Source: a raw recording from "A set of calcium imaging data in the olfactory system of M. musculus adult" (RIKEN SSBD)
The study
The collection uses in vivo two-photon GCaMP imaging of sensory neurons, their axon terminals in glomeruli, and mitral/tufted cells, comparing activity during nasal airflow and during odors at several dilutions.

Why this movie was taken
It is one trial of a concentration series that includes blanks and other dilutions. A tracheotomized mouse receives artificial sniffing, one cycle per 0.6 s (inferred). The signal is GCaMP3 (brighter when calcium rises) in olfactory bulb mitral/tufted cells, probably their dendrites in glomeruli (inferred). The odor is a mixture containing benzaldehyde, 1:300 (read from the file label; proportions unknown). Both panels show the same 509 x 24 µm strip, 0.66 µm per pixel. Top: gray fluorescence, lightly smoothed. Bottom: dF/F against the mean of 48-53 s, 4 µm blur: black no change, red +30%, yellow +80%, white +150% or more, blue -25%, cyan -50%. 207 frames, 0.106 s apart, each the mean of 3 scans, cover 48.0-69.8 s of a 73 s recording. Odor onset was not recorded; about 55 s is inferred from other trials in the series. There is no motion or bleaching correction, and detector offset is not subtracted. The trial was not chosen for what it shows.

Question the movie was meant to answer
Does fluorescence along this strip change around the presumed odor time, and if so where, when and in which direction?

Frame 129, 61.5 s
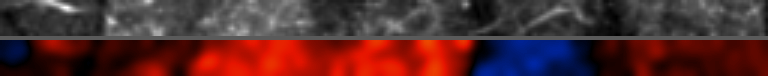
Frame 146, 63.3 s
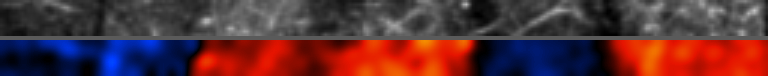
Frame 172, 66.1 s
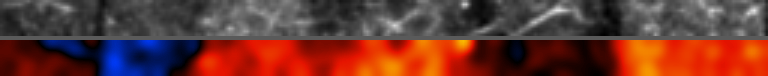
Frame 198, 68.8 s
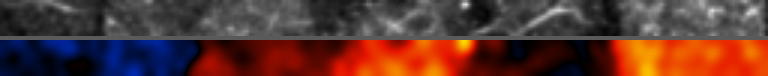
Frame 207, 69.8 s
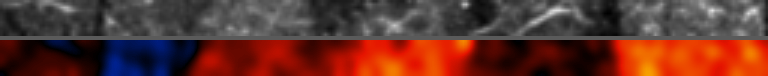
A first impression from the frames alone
A glomerulus re-excites after the response falls, and now peaks half a sniff away from its neighbours. Seen and measured in the notes: the patch crests with all others before odor and with the other early tuft during the first response, touches baseline near 62 s, then rebounds to about 50% with crests about 0.3 s away from the rest. Bent-dendrite patch crests at 69.1 and 69.6 s still fit the 0.6 s series seen before odor, so the end tuft moved and the rest did not. The notes report the same shift at 1:100 and 1:900 and not in a blank. Inference: the rebound is driven by a circuit state with a different timing, such as inhibition that cuts out the normal crest and leaves firing in the gaps, rather than by renewed ordinary sensory drive.

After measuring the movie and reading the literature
After odor, one glomerulus pulses against its neighbors
In three of three trials with a benzaldehyde mixture, one small patch of a mouse's smell center stopped brightening in step with each artificial sniff late in the trial and instead brightened about half a cycle away from its neighbors; it did not in a blank or with a very dilute other odor, and the cause is untested.

What cannot be tested comes first: there is no airflow trace, valve record or image of sensory terminals, so this movie cannot say whether the effect arises in the nose or in the bulb.

The observation itself is firm. Before odor, every patch along the strip brightens together once per artificial sniff, agreeing within about 0.04 s. During the benzaldehyde mixture the end tuft responds strongly, with its crest only about 0.1 s late. At 61.8 s its rhythm fades almost to nothing, and by 62.1 s it is back reversed. Against the bent-dendrite patch it stays 0.27-0.30 s away, close to half a cycle, until the excerpt ends; the same measure in blank and pre-odor windows has a spread of 0.014 s. The reversal fills the tuft and stops at the dark gap, and both panels give the same timing. Averaging of scans is common to all patches and could not reverse one alone.

The tuft reverses in 3 of 3 benzaldehyde trials and 0 of 2 controls, all apparently one field of one mouse. The controls never excited it strongly, so a matched control is missing.

Two parts of the reader's account fail. The response need not fall first: at 1:900 the tuft reverses while about 0.75 above baseline. Nor is the tuft always alone: patch B reverses at 1:100.

As to cause, three reversals cluster at 61.8-62.1 s, and the blank shows a bump in two patches just before, so I infer that odor delivery had ended. Clean air sniffed over lingering odorant could then make drive lowest where it had been highest. But several measurements count against this. Only 4 of 8 strongly excited patch-trials reverse; patch D stays equally raised after odor with normal timing in all three trials; and at 1:100 the tuft reverses only seconds later, on recovery from silence. Local inhibition, as the reader proposed, or sensory neurons in depolarization block remain nearly as likely. The lack of a notch in the waveform speaks weakly against inhibition, because the indicator is slow. I put lingering odorant at 0.35, inhibition at 0.3 and block at 0.2.

The record does not mention the effect. The probable source, Iwata et al. 2017, was not available, and its Figure 6 or S6 may plot these trials. The nearest paper I opened, PMC7378796, reports odor-evoked advances of tens of milliseconds in mitral cells. What is left as new is a half-cycle reversal of a whole tuft late in the trial. Terminal imaging with an airflow record would settle where it arises.

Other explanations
1. Bulb inhibition cutting out the normal crest (the reader's). Probability 0.3. For: patch-specific with a sharp border; D and E keep phase; some patches are suppressed below baseline. Against: at 1:300 the reversed modulation (0.23-0.27) exceeds the pre-odor rhythm (0.13); waveform is nearly sinusoidal (second harmonic 0.02 of first) without a notch, though GCaMP3 and three-scan averaging make this weak. No blocker test.

2. Sensory neurons near depolarization block, firing on recovery between sniffs. Probability 0.2. For: at 1:100 F goes silent (amplitude 0.00-0.01) and returns reversed. Against: F at 1:900 reverses without silence. No terminal recording.

3. A different set of cells dominating the tuft (mitral and tufted cells lock to different phases). Probability 0.08. Against: uniform across the tuft. Cell types not identified.

4. Motion, focus, bleaching, aliasing, neuropil leak or display. Probability 0.03. Against: neighbors in the same frames keep phase; shift at most 0.24 µm; both panels agree; absent in controls.

Remaining 0.04: other causes, including mixture components leaving at different times.

A phase near -0.2 s is not exotic: during 1:100 odor A crests at -0.22 and C at -0.18 s.

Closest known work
Nearest opened: PMC7378796 (passages). Same: odor changes sniff timing of bulb output; putative mitral cells fire earlier during excitatory responses (about 269 to 207 ms after inhalation onset); putative tufted cells show inhalation-linked hyperpolarization. Differs: shift of tens of ms during odor, single cells. Left as new: a half-cycle reversal of a whole tuft around or after odor end.

PMC3578271 (passages): juxtaglomerular OFF responses and rebound firing after odor. Same: excitation after offset. Differs: other cells, no phase reversal in passages read.

PMC8059884 (passages): glutamate input to mitral/tufted cells can outlast odor. Differs: no reversal in passages read.

PMC4672005, PMC6597857, PMC3027679, PMC5179112: passages opened on concentration, inhalation timing, flow rate and a respiration-gating model; no matching reversal in them.

PMC4208450 and PMC3626767: abstract openings only; retronasal odor drives glomeruli, relevant to return flow.

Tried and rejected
- My first wording, 'strongly driven glomeruli reverse at odor end': only 4 of 8 strongly excited patch-trials reverse, so narrowed to F, plus B once.
- Averaging and excerpting: each frame averages three scans over 0.106 s, about 5.7 frames per cycle, the same for every patch; this blunts waveform but cannot reverse one patch only. The excerpt ends at 69.8 of 73 s, so duration is a lower bound. The strip is one plane without motion correction.
- Display: gray and color panels agree in phase, though both derive from the same raw data.
- Period drift: at most about 0.09 s; F also measured against E.
- Motion: at most 0.24 µm in-plane; focus only indirectly excluded, by neighbors.
- Shared optical rhythm: F falls to 0.00-0.01 at 1:100 while neighbors oscillate.
- Notch test for clipped crests: none found, weak.
- Blank field is shifted; regions were moved by eye.

